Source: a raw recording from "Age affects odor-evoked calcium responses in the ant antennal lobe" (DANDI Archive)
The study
The authors use volumetric two-photon calcium imaging of the antennal lobe in living clonal raider ants (Ooceraea biroi) to ask whether odour coding differs between young, nurse-like ants (about two weeks old) and older, forager-like ants (about two months old).

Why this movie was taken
It is one of many recordings covering five general odorants, two alarm pheromones and the paraffin oil solvent, not chosen for what it shows. Here an 18-day-old worker receives 48% ethanol, a general odorant, triggered from 2.4 to 7.4 s. GCaMP6s (brighter when calcium rises) is in Orco-positive olfactory sensory axons in the glomeruli. Right antennal lobe; up is lateral, right is anterior, though the picture may be rotated or mirrored. Top row: mean of 4 planes 25-70 µm deep; bottom: mean of 4 planes 85-130 µm deep. Left: fluorescence, with separate contrast per row. Right: dF/F against the first 3 volumes (dark grey none, brighter a rise, black a fall). There are 40 volumes, 1.21 s apart, from 0 to 47.18 s; 0.385 µm per pixel. Only 8 of 33 planes are used, so some glomeruli are missed. Planes are aligned in x and y only; depth shifts can cause flicker or mottling, and bleaching, slow dimming; neither is corrected.

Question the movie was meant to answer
Does calcium in the glomeruli change when this young ant is given ethanol, and if so where, when and for how long?

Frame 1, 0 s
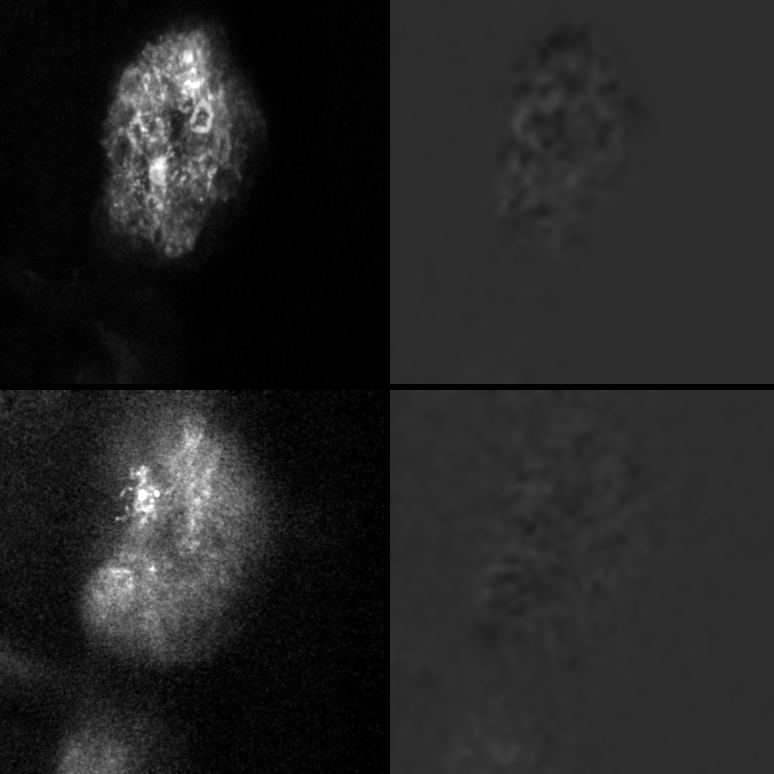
The antennal lobe is the ant's first olfactory relay, and here we see only its sensory input. Odorant receptors paired with Orco form cation channels in the antennal neurons. When an odorant opens them, spikes travel down the axons and calcium enters the terminals, where it drives transmitter release onto projection neurons and local interneurons. From work in this and other insects, axons sharing a receptor generally converge on one glomerulus, and clonal raider ants have about 500 glomeruli, so an odour should appear as a spatial pattern of active glomeruli. GCaMP6s reports that presynaptic calcium, not the output of the lobe. The experiment asks which glomeruli ethanol recruits in this young worker, and for how long.

No stimulus has been triggered yet, so the axons are at rest. In the shallow planes their terminals pack the lobe into a mosaic of small compartments, some with bright rims around dimmer cores. The deeper planes are hazier, probably from scattering, with one bright tuft of puncta and a rounded compartment at the margin. Brightness here mixes reporter amount, axon density and resting calcium, so bright glomeruli need not be active ones. The dF/F is nearly flat with faint mottling and no glomerulus-shaped rise, although this volume is part of its own baseline.

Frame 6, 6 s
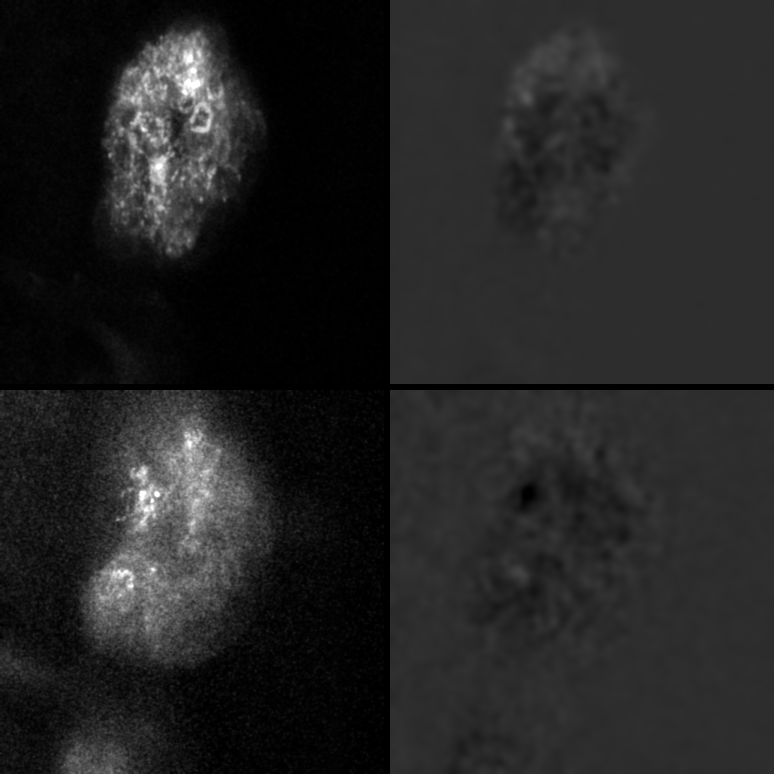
About 3.6 s after the ethanol trigger, sensory axons at the lateral end of the shallow lobe brighten, probably the start of an odour-driven calcium rise. Up to 5 s, dF/F mostly mottles and drifts slightly below baseline. At 6 s the lateral fifth of the shallow lobe rises by about 9%, and a small spot on its posterior side by about 25%, while the middle falls slightly. In the deeper planes the punctate tuft dims most, building over the last three volumes, as a small spot in the rounded marginal compartment brightens.

The lateral terminals keep the same fine pattern as they brighten, which fits calcium entry better than new tissue moving into the planes. A delay is expected, since odour must reach the antenna and GCaMP6s rises slowly. The tuft's fall could be lost resting calcium, if ethanol silences receptors or GABAergic interneurons inhibit the terminals. But the rounded compartment's bright arc has sharpened as the tuft's puncta changed pattern, so I favour movement for the tuft. The lateral rise still needs to persist.

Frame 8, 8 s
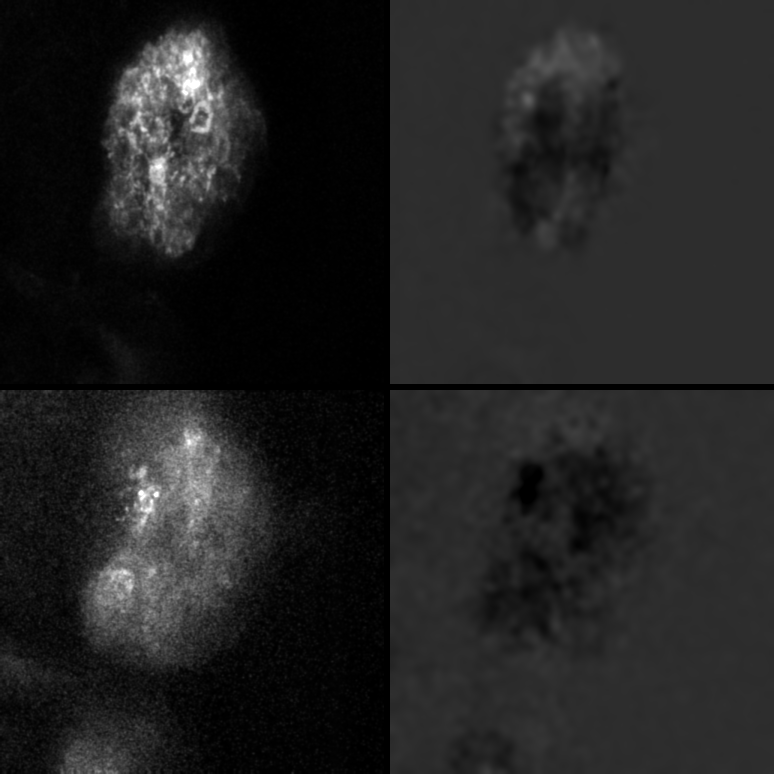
The lateral shallow axons hold and strengthen their rise at 7 and 8 s, so calcium has probably entered the terminals of several neighbouring ethanol-sensitive glomeruli. The lateral fifth is now about 13% above baseline, with patches near 25 to 30%, and its fine mosaic is almost unchanged. The rise forms a cap about 40 µm wide rather than one outlined glomerulus. Neighbouring glomeruli activated together, blurred by averaging four planes, would look like this, though the cells cannot be assigned to single glomeruli.

Elsewhere the signal falls: by about 7% in the rest of the shallow lobe and about 11% in the deeper lobe, deepest in the punctate tuft. Widespread GABAergic inhibition of the terminals, or ethanol suppressing resting receptor activity, could lower calcium this way. However, the rounded compartment's bright arc has become a fainter ring, the spot that brightened there at 6 s is gone, and tissue outside the lobe also dims. Together these favour slow tissue movement or tilt in depth, perhaps with some bleaching. The trigger ended at 7.4 s, so a lateral rise that decays faster than the other signals fall would strengthen the case for an odour response.

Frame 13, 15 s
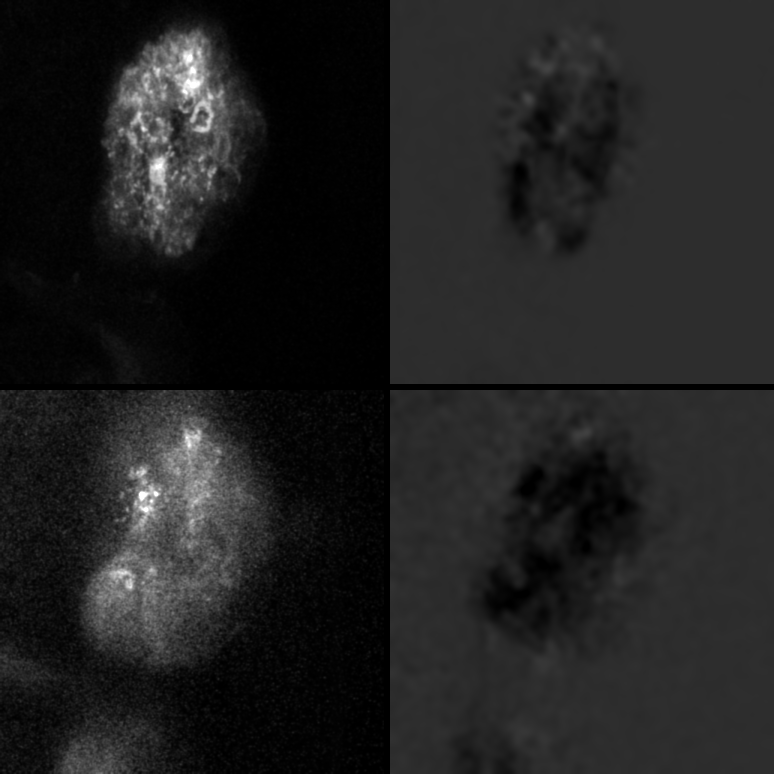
The lateral sensory axons hold their rise to about 10 s and then lose most of it within about 2.4 s, as calcium clearance and slow GCaMP6s unbinding would give once ethanol leaves the antenna. The lateral fifth of the shallow lobe is near 13% at 10 s, 8% at 11 s and 3% at 12 s, and only faint specks remain at 15 s. The rest of the shallow lobe dims by only about 3% between 10 and 12 s, so general dimming cannot account for the whole decay. Onset during the trigger, a plateau and a quick decline make an odour-evoked calcium response the likeliest reading.

The falls elsewhere behave differently. They spread through the deeper lobe and keep growing more than 7 s after the trigger, which weakens brief ethanol-evoked inhibition as their cause, although lingering odour could prolong it. The rounded compartment's ring has become a short hook, and in the shallow lobe the strongest fall now hugs the posterior margin. Both fit continued tissue drift, probably with bleaching.

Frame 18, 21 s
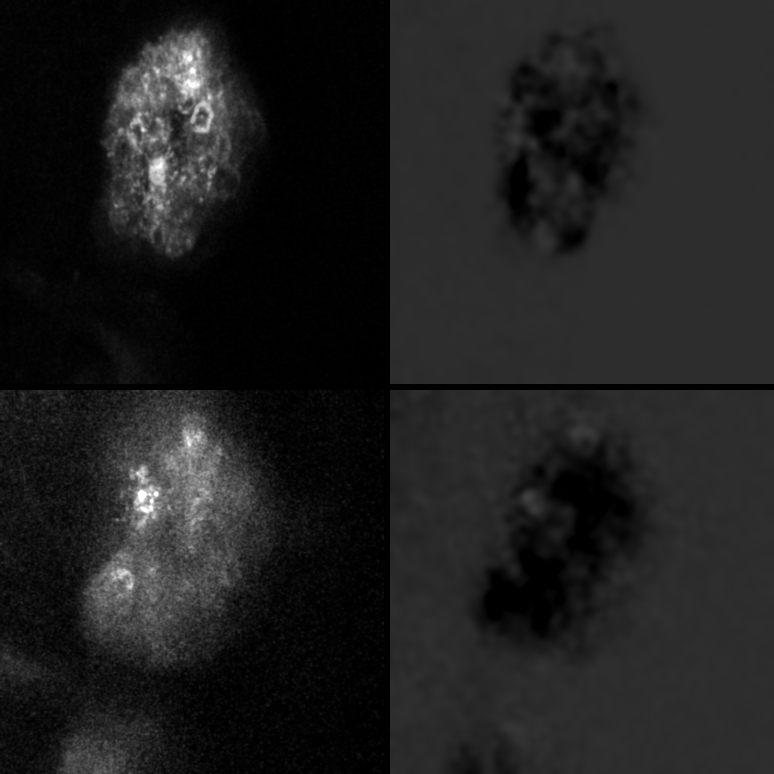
The lateral sensory axons have ended their probable ethanol response and show no second rise 9 to 14 s after the trigger ended. The last specks of the shallow cap fade, and that end slips a few per cent below baseline as the rest of the shallow lobe also dims. This late loss is probably the same drift or bleaching added after calcium had returned to rest. In the deeper planes the fall intensifies through the anterior lobe and the rounded compartment.

The punctate tuft goes the other way: its fall shrinks from about 16 s, and a small spot there rises slightly above baseline by 19 and 21 s. Bleaching cannot reverse like this. Rebound firing after inhibition could, but would probably begin sooner after ethanol stopped. The tuft's puncta have also rearranged, while the rounded compartment's hook has opened into an arc, so different axon terminals are probably moving into the imaged planes. This supports my earlier reading of movement in the tuft; bleaching may still add to the broad fall.

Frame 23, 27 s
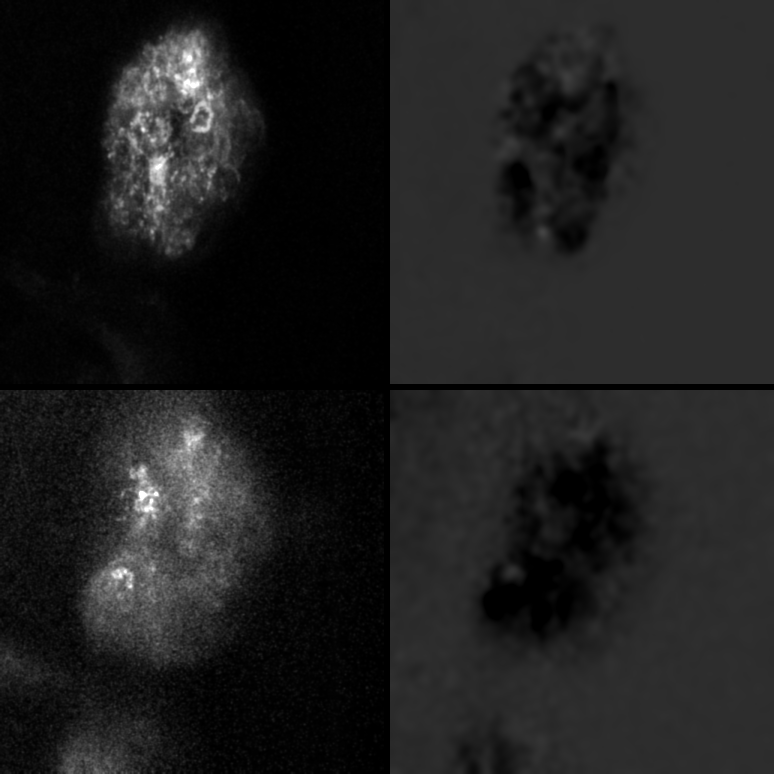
The sensory axons show no new calcium response 14 to 19 s after the trigger ended, and the widespread loss of signal has largely levelled off rather than recovered. At 24 s both depths dim further for a single volume and mostly rebound by 25 s, while tissue outside the deep lobe does the opposite and briefly brightens. A lobe-wide dip that reverses within about 1.2 s is probably a brief shift in depth, since calcium refilling and GCaMP6s binding would rarely reset so many terminals at once, and Orco axons would not brighten the outside tissue.

The small rise in the punctate tuft fades back. One beside the arc of the rounded compartment appears at 22 s, vanishes in the 24 s dip and then returns only to about baseline. The arc itself has brightened into puncta, and the ring-like glomeruli near the posterior shallow margin have changed outline. Terminals are therefore probably still moving through the imaged planes. The plateau also argues against steady bleaching as the whole cause, although long-lasting inhibition cannot be excluded.

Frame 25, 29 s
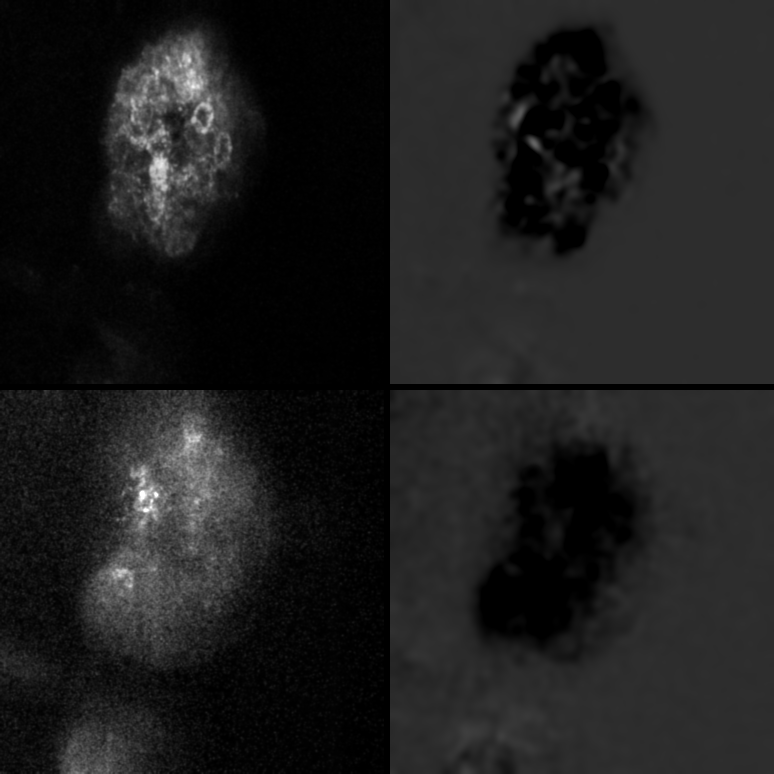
The antennal lobe probably shifts abruptly in depth here, about 21 s after ethanol ended, so different sensory terminals lie in the imaged planes. The deeper lobe darkens first, at 28 s, while the shallow lobe barely changes; at 29 s the shallow lobe falls sharply over nearly its whole extent. If shallow planes are scanned first, a movement starting partway through the 28 s volume would give this order.

The shallow glomeruli also change shape: the ring-like ones near the posterior margin open into a wider outline, and another ring appears on the anterior side. The only bright dF/F slivers trace those posterior rims, so they are probably axon-rich rims moving into view rather than calcium entry. At 29 s the tissue outside the lobe returns to about baseline while the lobe stays dark, which inhibition of Orco axons would not explain. Muscle contraction or a body movement could displace the brain this way. Unlike the earlier lateral rise, which left the fine pattern of the terminals intact, this change redraws the glomeruli.

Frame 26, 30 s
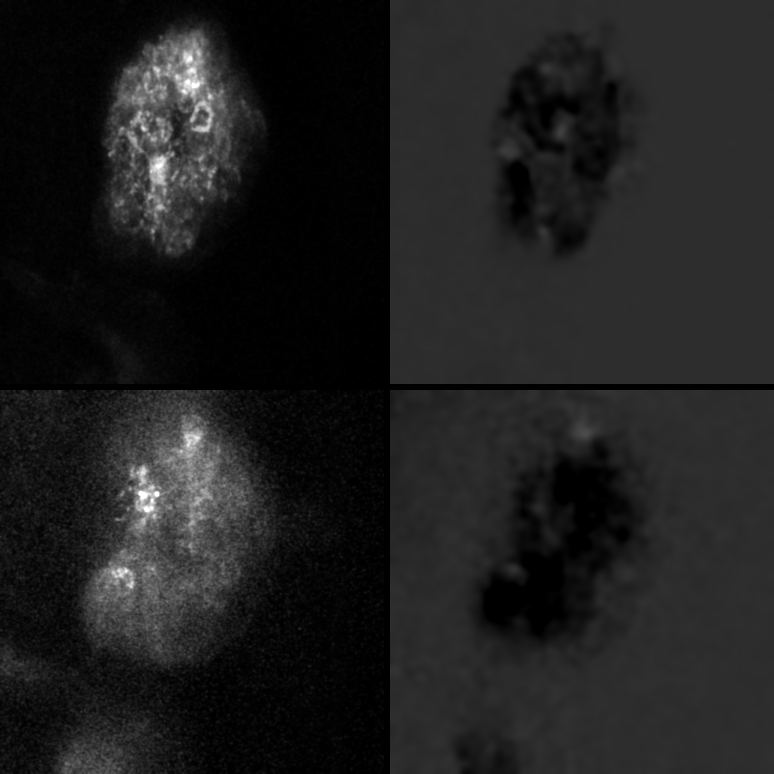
The antennal lobe mostly springs back from the depth shift of 28 to 29 s, so the shallow axon terminals regain much of their signal within one volume, about 23 s after ethanol ended. Their shapes return with it: the ring-like glomeruli near the posterior margin close from a wide outline into compact rings, and the extra anterior ring is lost from view. The bright dF/F slivers on those posterior rims vanish too, supporting my reading that they were rims moving through the planes rather than calcium entry.

Tissue outside the lobe dims again as the lobe brightens. Release from inhibition of Orco axons could raise terminal calcium, but would not explain that opposite change or the altered outlines. The lobe returns to about its plateau of 27 s, not to its starting signal: a posterior shallow strip and much of the deeper lobe stay well below baseline, probably because slow drift, perhaps with bleaching, remains. The lateral deep puncta show a slight flickering rise, and a spot beside the rounded compartment's arc stands out only because it is near baseline amid the fall; neither counts as an odour response.

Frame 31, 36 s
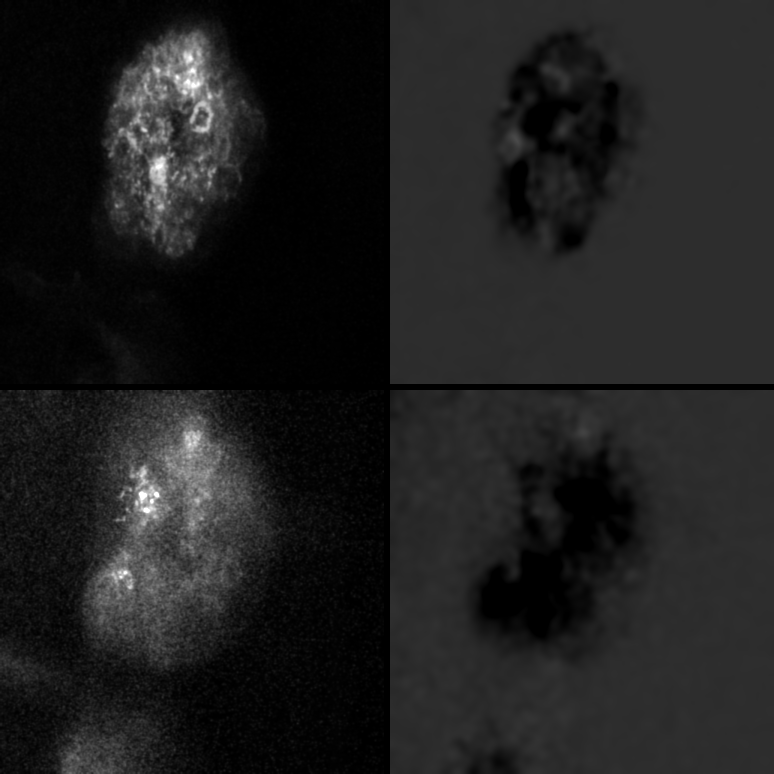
The sensory axons show no further calcium response up to 29 s after the trigger ended, and the abrupt rebound of 30 s gives way to slow drift. In the shallow lobe, the fall among the ring-like glomeruli deepens into a compact patch, and the most posterior of those rings loses a little of its outline while the anterior one stays intact. A weak rise persists at the posterior margin, directly beside the strip of strongest fall. That pairing suggests terminals shifting through the planes rather than odour-driven calcium entry.

In the deeper planes the fall strengthens to about 35 s and eases slightly at 36 s. The spot beside the rounded compartment's arc sinks below baseline as the arc shrinks to a few puncta, while the weak rise at the lateral puncta flickers. Changed structure again favours movement, probably with some bleaching. Persistent inhibition of the terminals is not excluded, but would not by itself reshape the arc.

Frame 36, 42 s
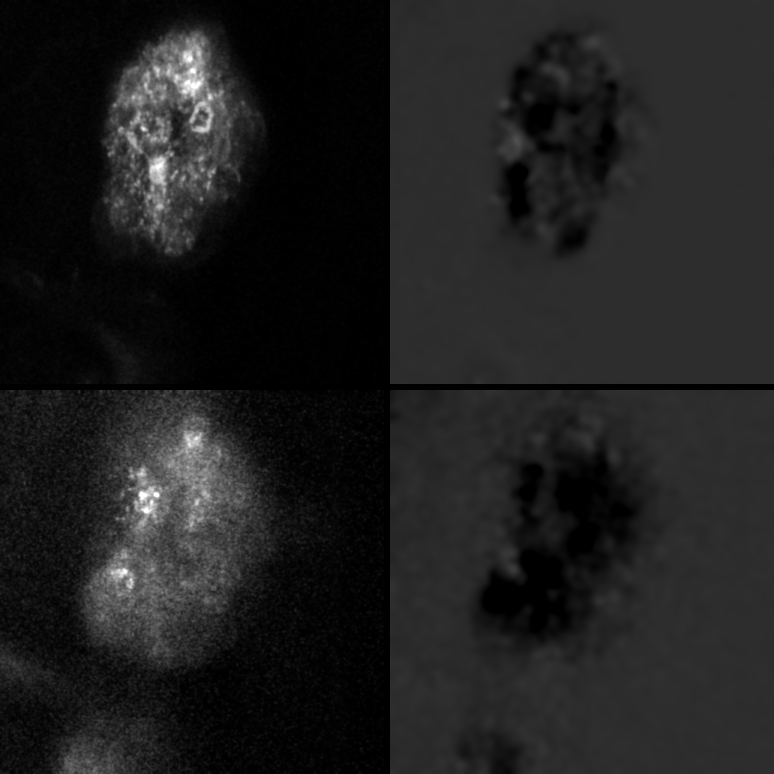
The sensory axons show no late calcium response up to 35 s after the trigger ended, but the lobe probably makes another brief depth shift. At 40 s signal falls across both depths, then largely returns by 41 s, much like the dip at 24 s. The posterior ring-like glomerulus, which had a clear outline at 39 s, breaks up in that volume and closes again by 42 s, while the anterior ring stays intact. Calcium could change the brightness of terminals, but would not by itself redraw a glomerulus and restore it. The irregular recurrence suggests spontaneous body or muscle movement rather than anything timed by the odour.

By 42 s the shallow fall is patchier and weaker than at 36 s, so bleaching cannot explain all of it. In the deeper planes a faint rise returns beside the rounded compartment's arc as the fall along the tuft strengthens, mixed changes that fit slow tissue drift better than a late ethanol response.

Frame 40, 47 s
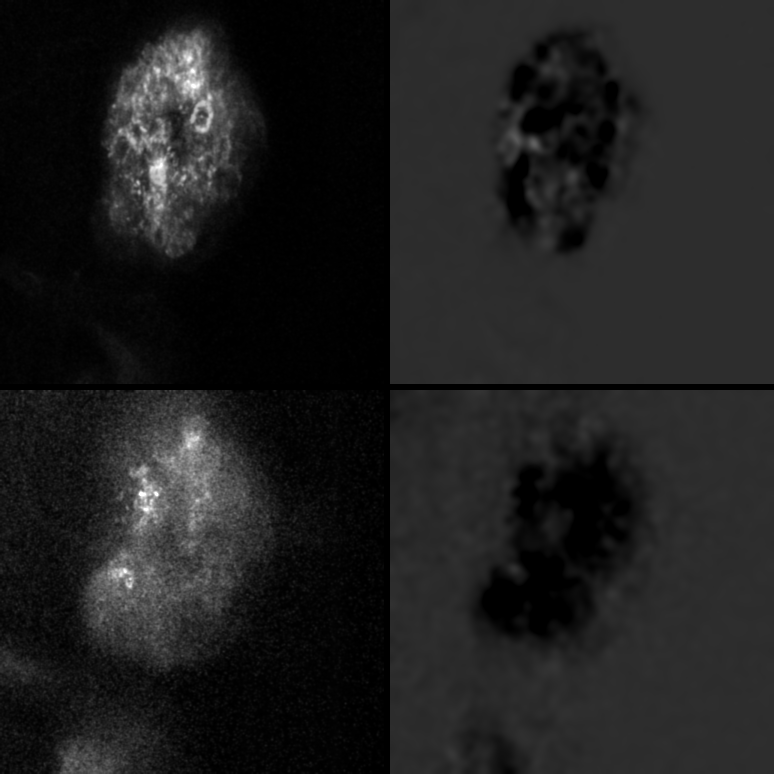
The lobe probably makes another depth shift at 46 s, about 39 s after the trigger ended, and the sensory axons show no late calcium response. Signal drops at both depths in one volume, erasing the small rise that had grown beside the rounded compartment's arc to about 20% at 45 s. By 47 s the deeper terminals partly recover and that spot returns to about baseline, while the shallow fall stays patchy. A lobe moving back partway through a volume scanned shallow-first would give this order. The posterior ring-like glomerulus loses its outline again while the anterior ring persists, as expected if terminals move through the planes rather than change their calcium.

Over the whole recording, the lateral shallow rise, which begins by 6 s, holds at about 13% to 10 s and is nearly gone by 12 s, is the probable response to ethanol. It is the only rise that follows the odour's timing while the terminals keep their pattern. Movement could hide smaller responses, and unsampled glomeruli or Orco-negative neurons could respond unseen, so ethanol may recruit more of the lobe than is seen here.

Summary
Antennal sensory neurons carry odour signals to the antennal lobe, where spikes let calcium into their terminals and drive transmitter release. GCaMP6s reports calcium in Orco-positive terminals only. At 0 s, resting axons fill the shallow lobe with small compartments, some with bright rims; deeper planes show a punctate tuft and a rounded marginal compartment. Ethanol was triggered from 2.4 to 7.4 s. Axons across the lateral end of the shallow lobe brightened by 6 s, held about 13% above baseline from 7 to 10 s and were nearly back by 12 s, keeping their fine pattern throughout. This is probably an ethanol-evoked calcium response. Meanwhile signal fell through much of both depths, levelled off around 22 to 27 s and never fully recovered. Abrupt dips at 24, 28 to 29, 40 and 46 s partly or largely reversed. Glomerular outlines and puncta changed with them, so the lobe was probably moving in depth. Slow drift, perhaps with bleaching, probably explains most of the lasting fall; sustained inhibition is not excluded.

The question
Calcium probably does change, modestly and locally. The rise is in the lateral shallow terminals, with patches reaching 25 to 30%; it starts between 5 and 6 s, about 3 s after the trigger, and lasts about 5 to 6 s. It forms a broad cap, so it cannot be assigned to single glomeruli. A smaller lateral rise, about 7%, appears at the same time in another recording of ethanol in this ant, and is absent when the same ant receives propionic acid. One of two other young ants given ethanol shows a similar but larger lateral rise, near 20%, together with a strong deep glomerular response; the other shows no clear one. These comparisons favour odour over movement. The falls outlast ethanol, accompany changed structure and also occur with propionic acid, so they are not good evidence of ethanol-evoked inhibition. No solvent control was compared, small responses could be hidden, and some glomeruli were unsampled.

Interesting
1. Several shallow glomeruli, clearest in the persistent anterior ring, have bright rims and dim cores. Orco axons may end mainly in the outer layer, as axons from basiconic sensilla do in honeybee glomeruli (PMC4148592), leaving the core to other neurites. I am moderately confident of the hollow shape, less of its meaning. Co-labelling projection neurons and synapses in fixed brains would test it.

2. The deep tuft has coarse, separate puncta unlike the fine shallow mosaic. These could be large boutons or axon bundles cut across, perhaps of a distinct sensory class. Confidence is low, because scattering hides fine detail at depth. Sparse axon labelling or electron microscopy would show which.

3. The lobe appears to shift repeatedly at irregular times long after ethanol ended. Antennal, mouthpart or gut muscles could pull on the brain. I am fairly confident of movement, but not its source. Filming the body during imaging, with a calcium-insensitive structural marker, would test this and help separate movement from calcium.

